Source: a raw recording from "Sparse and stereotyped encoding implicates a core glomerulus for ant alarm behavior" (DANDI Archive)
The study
The authors image odour-evoked calcium signals in the antennal lobe, the first smell centre of the brain, in living clonal raider ants (Ooceraea biroi). They ask how alarm pheromones are represented across glomeruli, and how alike this is between individuals. Ants received alarm pheromones, general odorants or paraffin oil (negative control).

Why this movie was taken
It is one of many recordings, from the general odorant experiment; nobody chose it for what it shows. A 55-day-old transgenic worker (ObirOrco-QF2, 15xQUAS-GCaMP6s, ie1-DsRed) received 48% isopropanol from 2.3 to 7.3 s. GCaMP6s in olfactory sensory neuron axons brightens as calcium rises. Right antennal lobe; up is lateral, right is anterior, though the picture may be rotated or mirrored. Two-photon, 40 volumes at 0.83 per second, 0 to 47.18 s; 0.385 µm pixels. Left: fluorescence, maximum projection of 8 planes 15 µm apart (35-140 µm deep), dim planes brightened. Right: largest dF/F among planes against the first two volumes, black 0% or less, white +335%; falls are not shown. Sideways movement was cancelled per plane; depth drift and bleaching were not corrected. Movement or drift can cause speckle, patches or bright edges. Projection merges depths.

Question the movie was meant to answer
Does fluorescence in the antennal lobe change around the isopropanol stimulus, and if so where, when and for how long?

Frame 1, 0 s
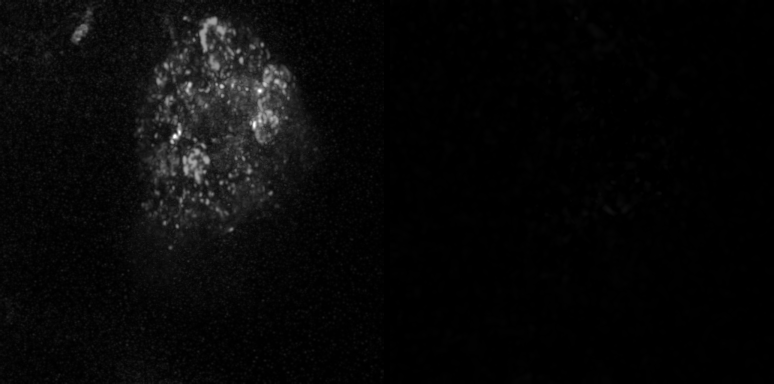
The antennal lobe is waiting for odour, its sensory axons showing only resting GCaMP6s fluorescence. Olfactory sensory neurons in the antenna carry receptors built from a tuned odorant receptor subunit and the shared co-receptor Orco. In insects, neurons with the same receptor generally send their axons to the same glomerulus, and clonal raider ants have about 500 glomeruli. When odour opens the receptors, the neurons fire, calcium enters their terminals and transmitter passes the signal to projection neurons and local interneurons. The sensor here sits in the Orco neurons, so the movie reads the lobe's input and not its output.

The axons fill a rounded neuropil with bright puncta, probably terminal swellings or clumped sensor, and some gather into rings and rounded clusters that are probably single glomeruli. Brightness at rest reflects sensor level and terminal density as well as calcium, so bright glomeruli need not be active ones. The dF/F map is almost empty, but this volume is part of its own baseline, so that cannot prove the neurons are silent.

Isopropanol arrives at 2.3 s. The test is whether it recruits a few glomeruli or many, and how quickly their calcium clears afterwards.

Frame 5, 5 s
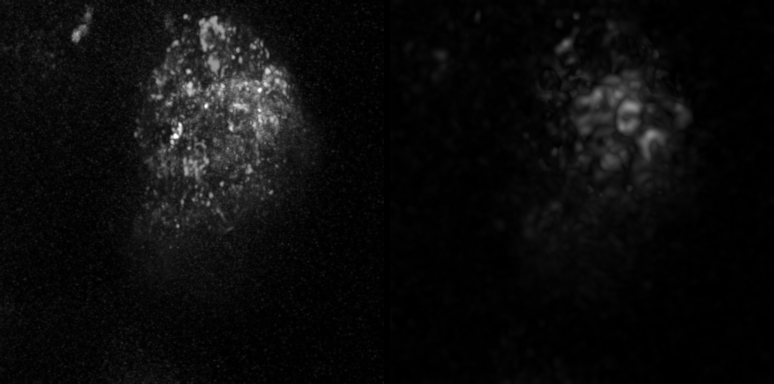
The sensory axons are now responding to isopropanol: calcium has risen in a cluster of neighbouring glomeruli, while much of the lobe shows little change. The dF/F map stays almost empty until odour onset, has only faint scattered patches at about 3.6 s, then brightens sharply by 4.8 s in the central to anterior lobe. The delay probably combines odour travel to the antenna, calcium build-up and GCaMP6s's slow rise, blurred by 1.2 s sampling.

Several active domains are rings or arcs with weaker centres. In honeybees, branches of some receptor neurons are mainly restricted to a glomerulus's outer region [PMC4148592]; a similar layout here could explain this. Fluorescence also rises between the resting puncta there, so the most active axons are not simply the brightest at rest.

Some resting clusters, including a ring near the anterior edge, have lost definition, suggesting a depth shift. That could produce the small speckles, but less easily this coherent cluster. Merged depths prevent an exact glomerulus count.

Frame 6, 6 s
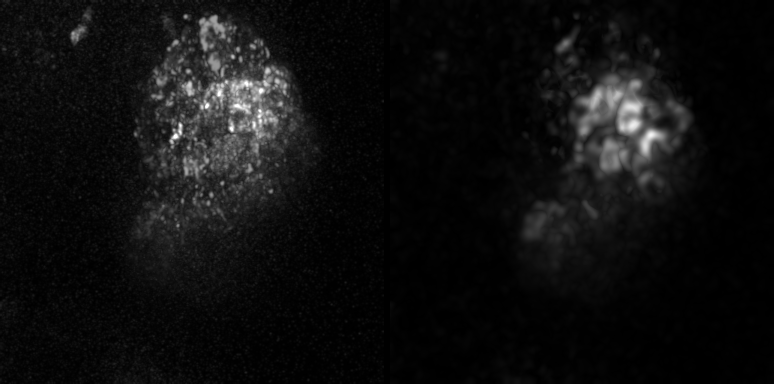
The sensory axons are still being driven while isopropanol flows, and calcium keeps building in the glomeruli that responded first. The ring-shaped domain and its hooked anterior neighbour keep their outlines but roughly double in dF/F, nearing the top of the scale. Growth in place fits continued firing within fixed terminal fields, with GCaMP6s summing the calcium, better than activity spreading across the lobe. Raw fluorescence brightens in the same region, while most lateral and posterior glomeruli still show little change. The input is therefore bounded, but it is not sparse: about two fifths of the imaged lobe area already exceeds +50%. In two-week-old workers, this odour at 48% also often recruits large parts of the lobe [PMC11265976].

More domains now stand out: an arc just medial to the hook, and a separate, weaker patch toward the medial-posterior edge, where raw fluorescence also rises. That patch was barely detectable at 4.8 s. It may receive less sensitive or slower receptor neurons, or simply have taken longer to rise above noise. Depth drift could contribute there, and a short streak between the two clusters may be a shifted axon rather than calcium.

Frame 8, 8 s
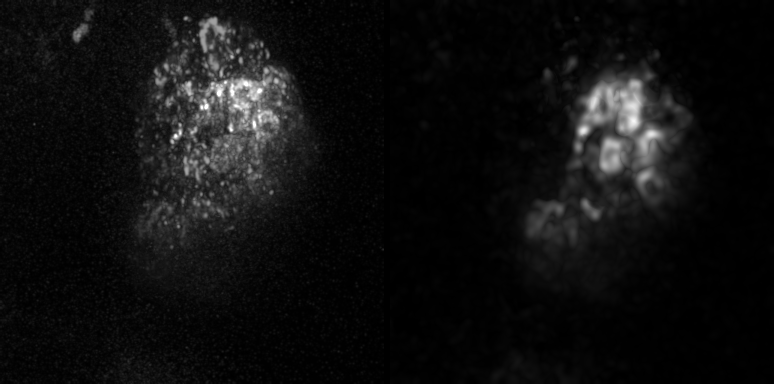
The sensory axons keep their calcium high about a second after isopropanol stops at 7.3 s, but the glomeruli no longer change in step. The hooked anterior domain is at its brightest so far as the odour ends and is dimmer by 8.5 s, while the squarish ring on the medial side of the cluster, the arc medial to the hook (now nearly a ring) and beads along the posterior edge brighten. Receptor types may differ in how fast they adapt or release odour. Lingering vapour and GCaMP6s's slow decay probably sustain the rest.

Part of this reshuffling could be depth: the resting ring near the anterior edge regains definition and the lateral speckle fades, as if the lobe moved back toward its baseline depth. The main cluster survives that shift, strengthening the case for real calcium. The short streak also persists and has thickened, so calcium in a small terminal field now seems likelier than a shifted axon. The medial-posterior patch stays weakly active.

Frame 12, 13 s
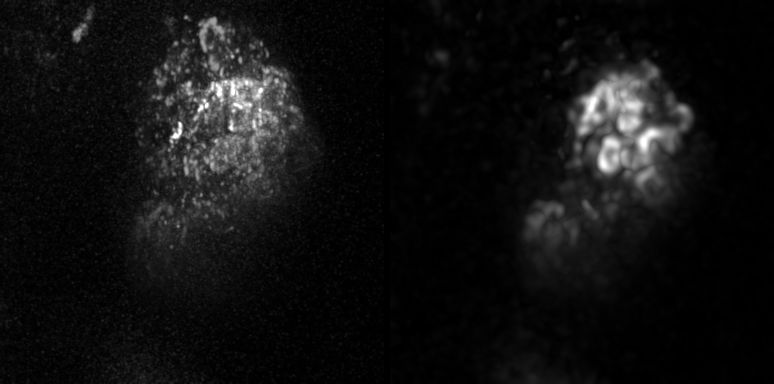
The sensory axons not only hold their calcium about six seconds after isopropanol stopped but gain more: the active cluster averages about +108% at 13 s, against +85% as the odour ended. GCaMP6s usually decays within a few seconds, so sensor lag alone is an unlikely explanation; probably vapour lingers around the antenna or the receptor neurons keep firing. In flies, receptor neurons keep firing for at least 1.5 s after very concentrated odour pulses [PMC4994068], which is far shorter than this. The domains stay in the same region, with most lateral glomeruli still little changed and the medial-posterior patch weakly active.

The hook is low until about 9.7 s and the squarish ring until about 11 s, then both brighten again by 12 to 13 s. The loop at the anterior edge, already faintly active during the odour, dims with the hook and returns stronger. The resting ring near that edge blurs again over the same interval, so a depth shift could explain part of this apparent second rise. That weakens my earlier reading of the hook's dip as receptor adaptation. The short streak flares and branches only at 10.9 s, then thins, so movement now seems likelier there than calcium.

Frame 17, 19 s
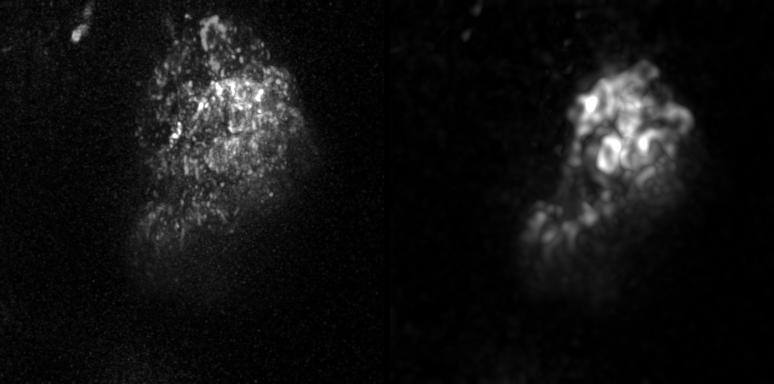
The sensory axons still show no general recovery about 12 seconds after isopropanol stopped: the main glomerular cluster keeps high dF/F and raised raw fluorescence, while most lateral glomeruli stay little changed. The cluster averages +104 to 106% from 16 to 18 s, then jumps to +120% at 19 s, the highest so far. The medial-posterior patch jumps in the same volume. The long plateau fits continued receptor drive, probably from residual vapour or slow clearance of a very concentrated odour, better than GCaMP6s decay alone. A shared jump within 1.2 s, with no new odour, looks more like movement than a fresh burst of input.

Within the cluster, a domain at the posterior edge and the squarish ring dip at 16 s and then climb to their brightest yet, whereas the arc medial to the hook only fluctuates and changes shape from a ring to a bar. Receptor types may be clearing or adapting differently, but a slow depth shift would also exchange signal between domains.

The medial-posterior patch looks stronger and joined to the cluster by small domains, yet these flare at 15 s, drop at 16 s and return only at 19 s. Movement probably explains much of this apparent spread, rather than newly recruited axons.

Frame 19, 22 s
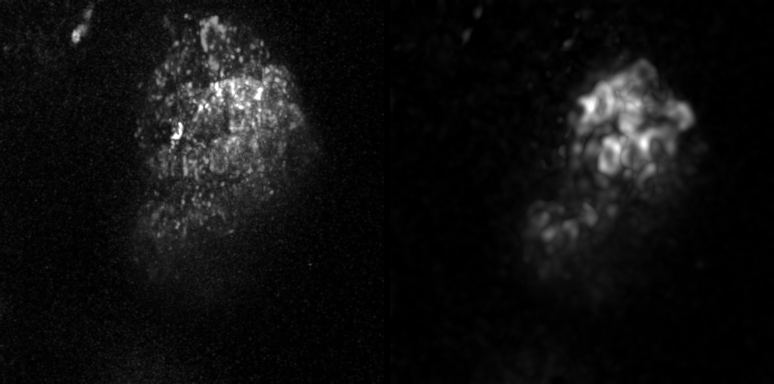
The sensory axons may be starting to recover, about 14 seconds after isopropanol stopped. At 21 s the cluster merely drops back from its 19 s flare to the earlier plateau, but by 22 s it averages about +96%, the lowest since 11 s. The posterior-edge domain, the squarish ring and the hook all dim over these two steps yet keep their outlines, while the anterior loop does not dim. A decline in place fits calcium being pumped and buffered out of the terminals faster than weakening receptor drive replaces it. It is still far from baseline, so some neurons probably keep firing.

The medial-posterior patch loses slightly more than the cluster, about a quarter against a fifth, mostly in the last step, and the small domains linking it to the cluster fade. Its receptor neurons may be less sensitive and drop out first as residual vapour thins. However, resting puncta also rearrange at 22 s, both there and in the central lobe, so a depth shift could account for so small a difference. Earlier dips reversed, so recovery remains provisional.

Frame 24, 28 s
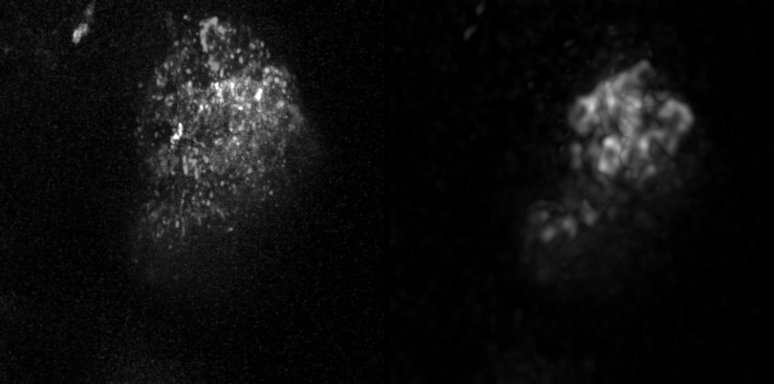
The sensory axons are slowly recovering: calcium falls further across the active cluster, from about +96% at 22 s to +78%, but is still well above baseline about 20 seconds after isopropanol stopped. The posterior-edge domain, squarish ring and hook all end dimmer than at 22 s, with small rebounds on the way, while the loop at the anterior edge holds up best. Because this decline has outlasted the earlier dips, recovery now looks real rather than provisional. It is much slower than GCaMP6s decay, so receptor drive is probably waning gradually as residual alcohol clears from the antenna. Bleaching is not a likely cause, because resting fluorescence in the unresponsive parts of the lobe stays steady.

The glomeruli keep their outlines and no new region joins, so the pattern of input outlasts the odour pulse even as its strength drops. The medial-posterior patch flickers, notably in its anterior beads, but persists, fading roughly in step with the cluster. That weakens my suggestion that its neurons drop out first; the sharp loss at 22 s was probably partly movement.

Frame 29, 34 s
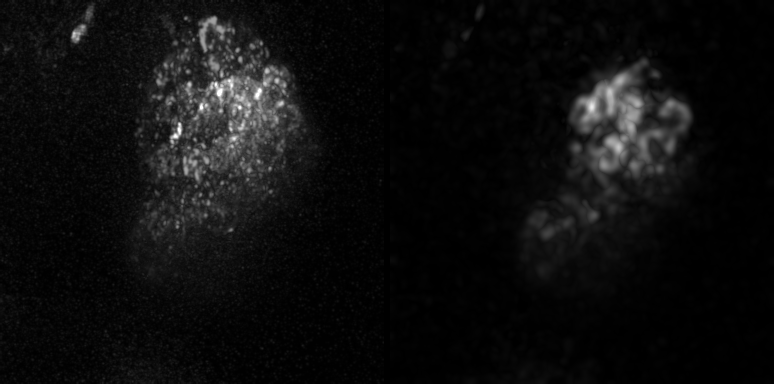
The sensory axons are still recovering slowly, and unevenly: about 27 seconds after isopropanol stopped, calcium remains well above baseline in the same glomeruli. The anterior loop, the squarish ring and the medial-posterior patch all end dimmer than at 28 s, but the posterior-edge domain does not. It flares with the squarish ring in a single volume at about 31 s, and at 34 s is at least as bright as it was at 28 s. The anterior loop therefore no longer holds up best.

Receptor types may release alcohol or adapt at different rates, so residual drive could persist longer in some glomeruli. However, the squarish ring changes shape after 31 s and resting puncta rearrange in the central lobe. A tissue shift, probably a local one since lateral puncta hold their pattern, may contribute to the flare and the ring's loss. Faint links toward the medial-posterior patch come and go, giving no good evidence of new recruitment. Most lateral glomeruli remain little changed, so the input keeps its boundary.

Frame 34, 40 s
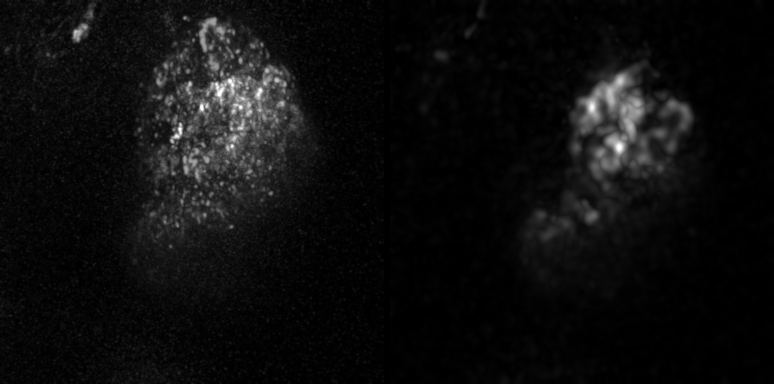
The sensory axons have not returned to rest about 33 seconds after isopropanol stopped, and the recovery has become patchy rather than steady, with the cluster average almost level. Calcium keeps falling in the hook and in the arc medial to it, but the anterior loop holds at its 34 s level. The posterior-edge domain flares for a single volume at about 38 s and ends close to where it was at 34 s. One corner of the squarish ring, facing the centre of the cluster, brightens from about 36 s and stays bright, although the rest of the ring does not.

Axons sharing a receptor should rise together, so such a local gain within one apparent ring suggests either an overlapping neighbouring glomerulus or a depth shift, rather than renewed odour drive. Speckle beside the cluster at 36 to 38 s also points to movement. The medial-posterior patch returns to its 34 s level after one bead flares at 35 s. No new region joins, so residual receptor drive probably still feeds the same broad but bounded set of glomeruli.

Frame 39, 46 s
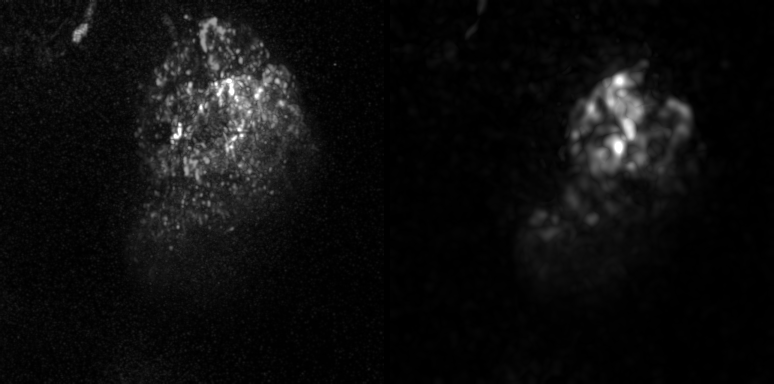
The sensory axons have still not returned to rest about 39 seconds after isopropanol stopped, and their calcium signal is now falling in some domains while rising in others, so the cluster average barely changes. The posterior-edge domain dims, clearly by 45 to 46 s, and the anterior bead of the medial-posterior patch fades. The anterior loop changes little. By contrast, the bright corner of the squarish ring grows brighter by 44 s and stays so, together with a short rod-shaped domain just lateral and anterior to it. A compact spot at the cluster's lateral edge also brightens, by about a quarter. Raw fluorescence rises in all three.

These local gains strengthen the idea that the corner belongs to an overlapping glomerulus or axon bundle rather than to the ring. No new odour pulse accounts for them. Resting puncta regroup progressively in the central lobe but not in the lateral lobe, so a depth drift of the whole lobe is unlikely. A local tissue shift that brings other terminals into the imaged planes is the more probable cause, though late firing cannot be excluded. Residual receptor drive may still sustain the wider plateau, but its exact strength is uncertain this late. The lateral lobe stays little changed.

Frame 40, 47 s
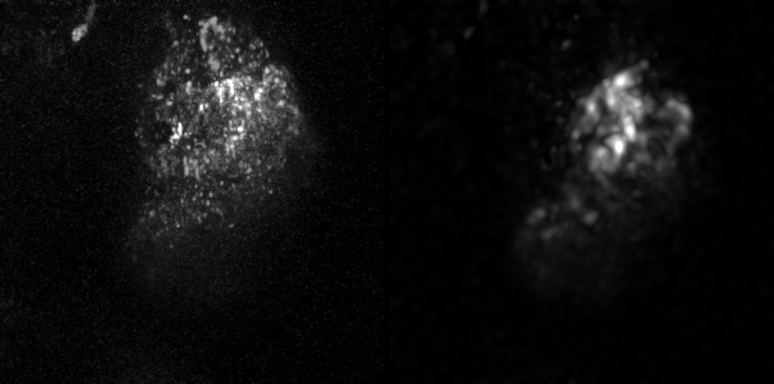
The sensory axons end the recording without returning to rest: about 40 seconds after isopropanol stopped, calcium still appears raised in much the same glomerular cluster, at about 70% of its plateau, with the medial-posterior patch faint. This last volume adds no clear event. The rod-shaped domain and the bright corner beside it stay strong, the anterior loop brightens, and small domains lateral to the rod change shape within a single 1.2 s step. Fresh speckle appears along the posterior side and resting puncta regroup, in the lateral lobe too, so a small movement explains these changes better than new firing.

Overall, isopropanol recruited a broad but bounded block of inputs, clear by 4.8 s, which kept gaining calcium after the pulse, declined mainly between about 21 and 28 s, and then nearly levelled off. Lingering alcohol at the antenna or continued receptor neuron firing probably sustained them. Movement makes late changes in single domains unreliable, but bleaching appears negligible. One trial without its paraffin oil control cannot show how much is odour-specific.

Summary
Receptor neurons in the ant's antenna send axons into the antennal lobe, where neurons sharing a receptor generally converge on one glomerulus. GCaMP6s in these axons therefore reports the lobe's odour input. At 0 s the axons showed only resting fluorescence. Isopropanol arrived at 2.3 s, and by 4.8 s calcium had risen in a central to anterior cluster of glomeruli. The signal roughly doubled by 6 s, when a weaker medial-posterior patch also stood out, while most lateral glomeruli changed little. The input was broad but bounded: about half the imaged lobe area exceeded +50% on the plateau. The response outlasted odour offset at 7.3 s and even grew, from about +85% to +105% across the cluster, staying there until about 21 s apart from a brief flare at 19 s. It fell to about +78% by 28 s, then nearly levelled off and was still raised at 47 s. GCaMP6s decay is too fast to explain this alone. Lingering alcohol or continued receptor firing probably sustained it. Central puncta regrouped gradually while lateral ones did not, so local tissue shifts probably caused some late exchanges between domains.

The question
Yes, the axons' fluorescence changes, and the movie answers partly. Onset and location are clear: the map is nearly empty at 0 s, the central to anterior cluster is bright by 4.8 s, and the 8 s frame shows it with the weaker medial-posterior patch. Raw fluorescence rises in the same places, and most of the lateral lobe stays little changed. A second isopropanol trial in this ant gave nearly the same map, while ethylpyrazine gave a different one, so the pattern is reproducible and at least partly depends on the odour. Duration is less certain. The response outlasts the odour and has not ended at 47 s, but movement and a two-volume baseline blur its late course; resting fluorescence elsewhere shows no bleaching. Merged depths prevent a glomerulus count, and no paraffin oil trial was available. Two other ants of similar age showed no comparable cluster, so this breadth may not be typical; isopropanol responses at 48% are known to shrink strongly between two weeks and two months of age [PMC11265976].

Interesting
1. Input persists about 40 s after the pulse. Receptor neurons may fire long after concentrated alcohol, or vapour may linger. In flies, calcium in receptor axon terminals stays high during long odours even as firing adapts [PMC6581506], so it need not mirror firing. In the repeat trial the same cluster fell to about 30% of its peak by the end, so the late plateau is not a fixed property. I am confident of persistence to about 20 s, less so later. Test with lower doses, a vapour detector at the antenna, antennal recordings and a calcium-independent reference channel.

2. Several active domains are rings with weak centres, as at 8 and 22 s; the raw rise is weaker in their centres too, so dividing by the baseline does not create them. Receptor axons may end mainly in the glomerular shell, as in honeybees [PMC4148592]. I am fairly sure of the rings, but not that each is one glomerulus. Test with fine z-stacks and synaptic and projection neuron labels.

3. Resting brightness does not predict response: the lateral ring, among the brightest structures at 0 s, barely changes, while dimmer terminals between puncta respond strongly. Bright axons may hold more sensor or fire spontaneously. I am fairly sure of the mismatch, though dF/F favours dim baselines. Test with an odour panel, absolute fluorescence changes and silenced antennae.

